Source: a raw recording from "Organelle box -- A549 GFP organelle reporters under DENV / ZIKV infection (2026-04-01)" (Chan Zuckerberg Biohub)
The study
Live A549 human lung adenocarcinoma cells, each well carrying one GFP-tagged organelle marker (SEC61B, TOMM20, EEA1 or CLTA), were imaged in 3D on a spinning-disk confocal every 6 h, uninfected or infected with Dengue or Zika virus, in two replicate wells each.

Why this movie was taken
It is one field of 17 from the Zika wells (C5, C6) with the EEA1 marker, here well C6; matching Dengue and uninfected fields allow comparison. It was not chosen for what it shows and may be uneventful. Left panel: GFP-tagged EEA1, a marker for early endosomes, as a maximum projection that may not span the whole cell depth, shown with gamma 0.7; the brightest parts can saturate. Right panel: label-free phase, one plane, same field. Scale 0.352 µm per pixel. Only 4 frames, at 0, 6, 12 and 18 h after the first frame; filming began a few hours after virus was added (exact delay and dose not given). No channel shows which cells are infected. Cells can move, divide or detach unseen between frames. Bleaching, drift and focus are uncorrected, and fields of one well may overlap.

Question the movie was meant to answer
Do the EEA1 signal, and the cells' shape, number or arrangement, change over 18 h in a Zika-exposed well, and if so how?

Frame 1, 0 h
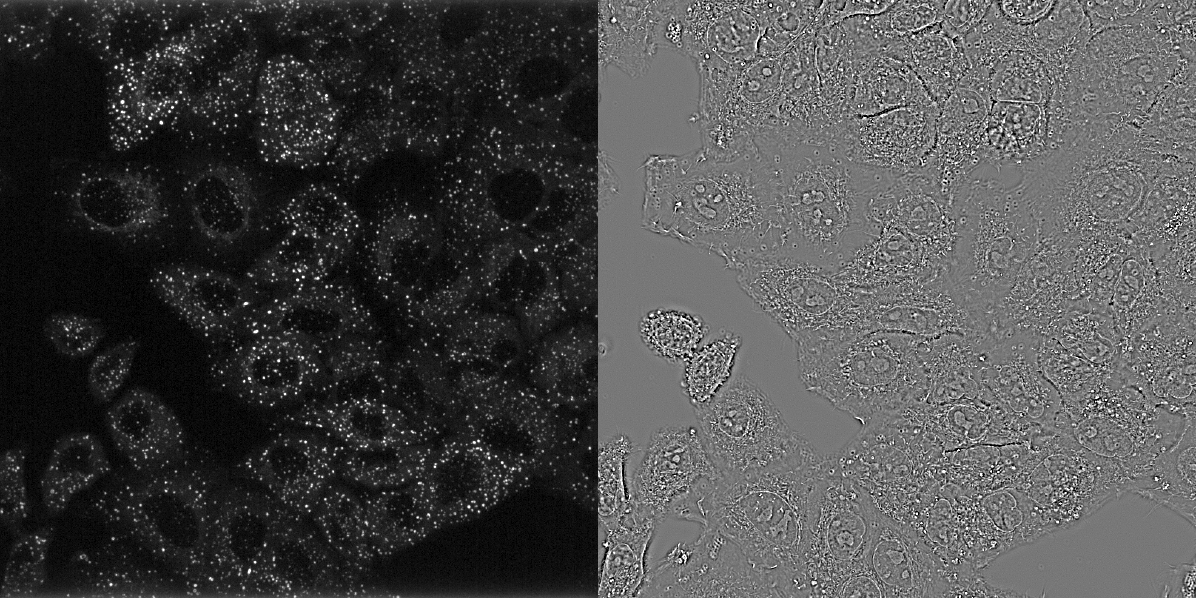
These A549 cells are running a dispersed network of early endosomes, the first sorting stations for material taken up at the plasma membrane. EEA1 is recruited from the cytosol by Rab5-GTP and the lipid PI3P, and tethers incoming vesicles so that they fuse. Here it marks many separate puncta throughout the cytoplasm over a faint, probably cytosolic, haze that leaves most nuclei dark; the few dots over nuclei probably lie above or below them in the projection.

Cells differ widely. Near the upper edge of the sheet, one cell and a compact pair abutting along a straight border carry many bright endosomes, while two flat neighbours show small, dim puncta and a perinuclear haze. The pair is thick enough to hide its nuclei in the projection and may be recent sisters. Differing reporter expression could explain the contrast as well as differing endosome load.

The cells form a mostly continuous epithelial sheet, with about 14% of the field still open, and many have clear nuclei and nucleoli. Two compact, granular cells at the margin may be poorly spread, entering or leaving division, or stressed.

In other work, Zika enters through clathrin-coated vesicles, meets EEA1 within minutes and fuses in late endosomes [PMC6500006]; it replicates on ER membranes. Because virus was added hours ago, much entry has probably already happened, so the film mainly tests later effects on endosomes and cell survival. Nothing here distinguishes infected from uninfected cells.

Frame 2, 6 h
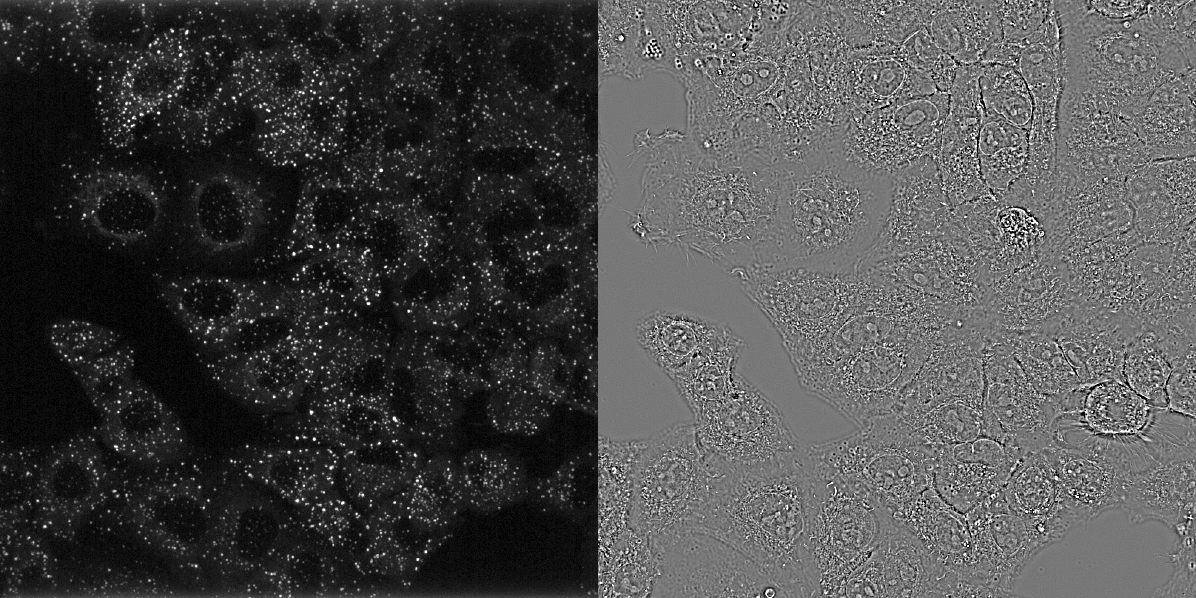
The early-endosome system holds its state while the cells around it move, spread and probably divide. EEA1 still marks separate puncta scattered through the cytoplasm, with no general clustering or swelling. The compact bright pair at the upper edge has spread, so that each cell now shows a large nucleus and its puncta cover a wider, less sharply bounded patch. The patch keeps its brightness, and signal across the cell-covered area has not fallen, so spreading explains its lower prominence better than bleaching or EEA1 loss.

The two compact marginal cells have flattened and now form a strip with the cell below. Regained spreading argues against their having been dying; they may have been recent daughters or late to attach.

Within the sheet, a cell has rounded up, held by retraction fibres, and its EEA1 puncta and haze fill a body with no clear dark nucleus. This is probably mitosis with the nuclear envelope broken down, though early detachment remains possible. Beside the lower gap, two compact cells with bright puncta lie where one large cell with similar puncta lay before, so it too has probably divided.

A very granular body about 15 µm across, lying on the sheet, could be a dying cell or debris. No widespread cell loss or other cytopathic effect is evident, which does not exclude infection.

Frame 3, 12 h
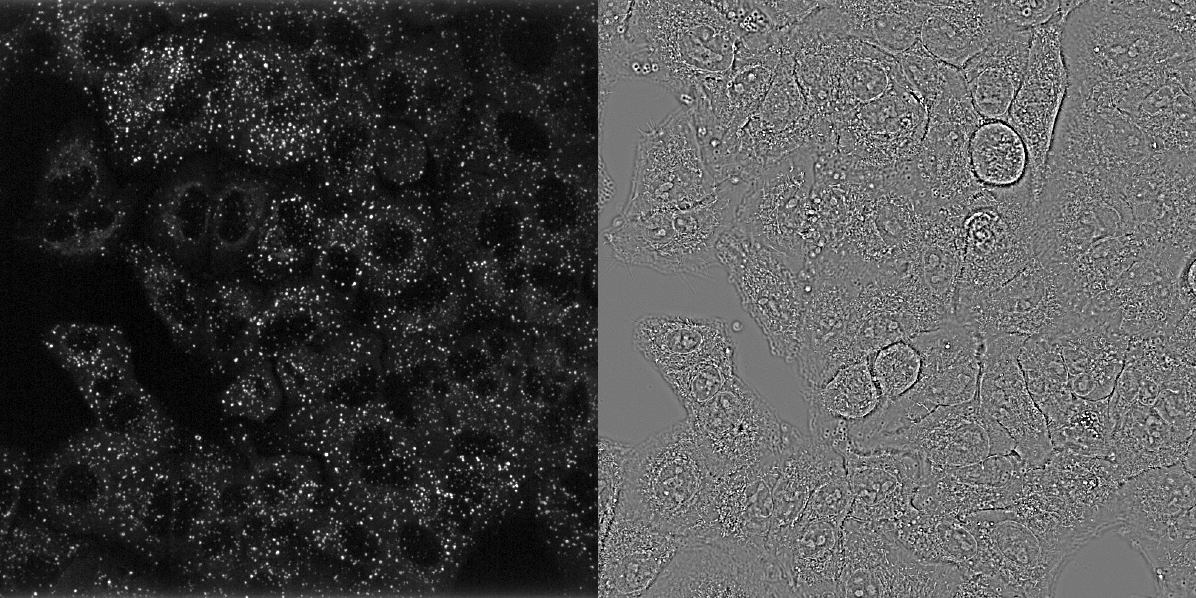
The sheet keeps growing in the Zika-exposed well, and its cells pass EEA1 patterns to their probable daughters. Where two flat cells with dim puncta and perinuclear haze lay, two groups of similarly dim cells now hold five nuclear profiles, mostly smaller than before. One group is a pair; the other has one single-nucleus cell beside a body with two small profiles, which could be binucleate, have a lobed nucleus, or be two cells. Both original cells probably divided unseen, though an incoming cell could contribute. Persistence of the dim pattern fits inherited low reporter expression better than a new viral effect.

The cell that rounded at 6 h is no longer round and flat cells occupy its place, supporting mitosis over detachment. Another cell has now rounded, with haze across its body and no clear nucleus, probably in mitosis; two adjoining rounded cells could be new daughters.

A granular body persists close to where one lay at 6 h, now over a cell with an ordinary nucleus and surrounding EEA1 puncta; it is probably the same remnant of a dead cell.

Cells have spread into the open margins, which fall from about 11% to 7% of the field. Elsewhere EEA1 remains punctate and dispersed, and the bright upper-edge cells stand out, arguing against EEA1 loss there. Continued growth does not exclude infection.

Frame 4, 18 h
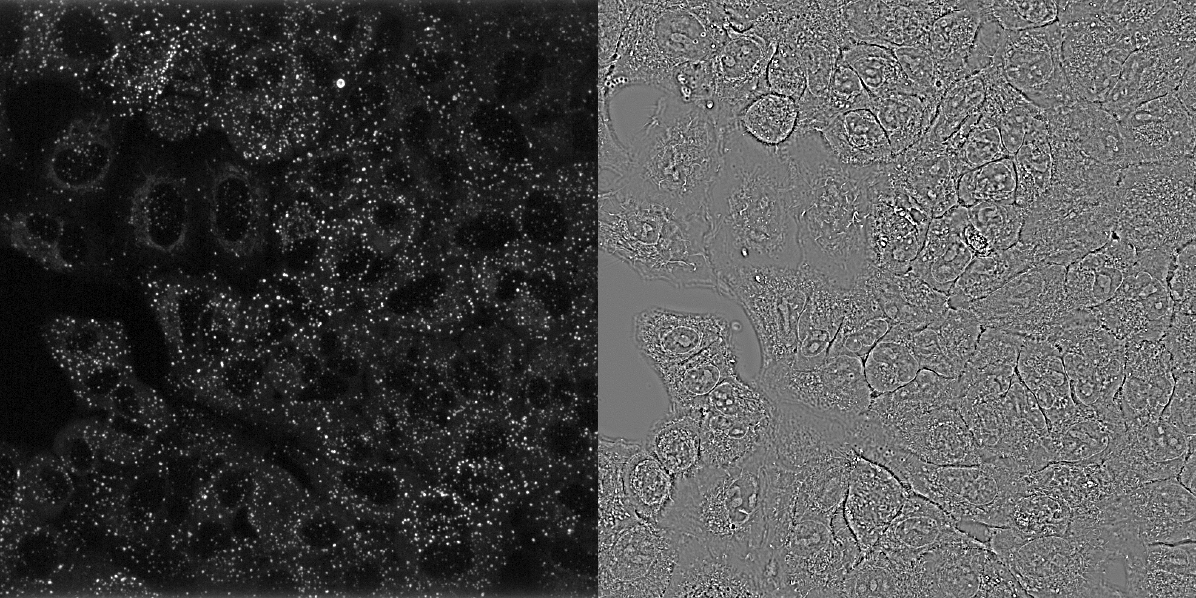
The sheet goes on dividing and closing its gaps without losing its early-endosome organisation; open space falls from about 7% to 4% of the field. The cell that was round at 12 h has given way to small adjoining cells, some probably its daughters. Of the two places held by adjoining rounded cells, one now contains a flat cell while the other still holds a domed one. Two compact, small-nucleus cells near the open margin occupy the place of one flat, large-nucleus cell, probably another division. Near the upper edge a cell has rounded, with EEA1 puncta across a body lacking a clear nucleus, so it is probably in mitosis.

The pair of dim sisters has separated and spread, with larger nuclei, consistent with growth after division. Their perinuclear haze looks thread-like and lies with fine threads visible in phase, so it may be partly autofluorescence, perhaps mitochondrial, rather than cytosolic EEA1 alone. The neighbouring dim body still has two nuclear profiles.

The bright upper-edge cell persists, now beside the rounded one, while the bright pair's place is dimmer and holds several smaller cells, as mixing or division would produce. Overall EEA1 signal has not fallen, so bleaching is an unlikely cause. One saturated ring nearby, about 3 µm wide with a matching dark spot in phase, could be debris or a swollen endosome; alone, it is no evidence of a Zika effect.

The granular remnant is now about 10 µm wide, perhaps being broken up or engulfed, but widespread cell death is absent. Infection's influence needs the uninfected fields.

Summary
A549 cells sort newly internalised material through early endosomes, where EEA1, recruited by Rab5-GTP and PI3P, tethers vesicles for fusion. At 0 h EEA1 marks many dispersed puncta over a faint haze, with brightness differing greatly between cells in a sheet with open margins. By 6 h two compact marginal cells and a bright compact pair have spread, a cell beside the lower gap has probably divided, and another has rounded on retraction fibres, probably in mitosis. By 12 h that cell is no longer round, another has rounded, two adjoining rounded cells may be new daughters, and two flat, dim cells have given way to dim cells with five nuclear profiles. By 18 h small cells occupy the site of the 12 h rounded cell, another cell has rounded, a marginal cell has probably divided, and the sheet is more crowded. A granular body, probably one dead cell, is seen from 6 h and is smaller by 18 h. Throughout, early endosomes remain separate and scattered, so growth and division proceed without visible collapse of this compartment.

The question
The cells change clearly; the EEA1 pattern changes little. Open space falls from about 14% to 4% of the field, cells appear more numerous and smaller within the sheet, and rounded cells give way to flat ones. EEA1 stays punctate, without general clustering or swelling: detected puncta go from about 41 to 46 per 1,000 µm² of cell-covered area, their median detected size is steady, and signal per area does not fall. Three uninfected fields also fill their gaps and keep dispersed puncta, reaching 42–44 per 1,000 µm², so nothing here stands out as a Zika effect. Crowding and cell thickness affect these figures, and subtle changes could be missed. Infected cells are unidentified, so the movie cannot show that Zika causes or prevents any change. Absence of widespread death is no evidence against infection: in another study, wild-type A549 cells kept their confluency for six days after low-dose Zika [PMC7349056].

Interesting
1. The dim, haze-rich pattern persists through probable divisions (0 to 18 h), and one resulting body has two nuclear profiles at 12 and 18 h. It could be inherited low reporter expression, with autofluorescence supplying the thread-like haze; an uninfected field also has a flat cell with perinuclear haze and few puncta, so the pattern does not need virus. Confidence is moderate for inheritance, low for the haze's source and for binucleation. Frequent imaging with a DNA dye would establish lineage; EEA1 antibody, a mitochondrial dye and untagged cells would identify the signal.

2. One upper-edge cell and an adjacent pair carry conspicuously bright endosomes; the single cell keeps them to 18 h, while the pair's place dims after 12 h as smaller cells fill it. They may overexpress the reporter, or have more uptake or endosome fusion. Confidence is high that cells differ, low on the cause. Transferrin uptake with total EEA1 staining would separate these, and staining for Zika envelope or NS proteins would test any link to infection.

3. Rounded, probably mitotic cells keep discrete EEA1 puncta (6, 12 and 18 h), so endosomes may be shared between daughters as separate organelles. Confidence is moderate, because DNA is unlabelled. Minute-scale 3D imaging with a DNA dye, counting puncta per daughter, would test this.

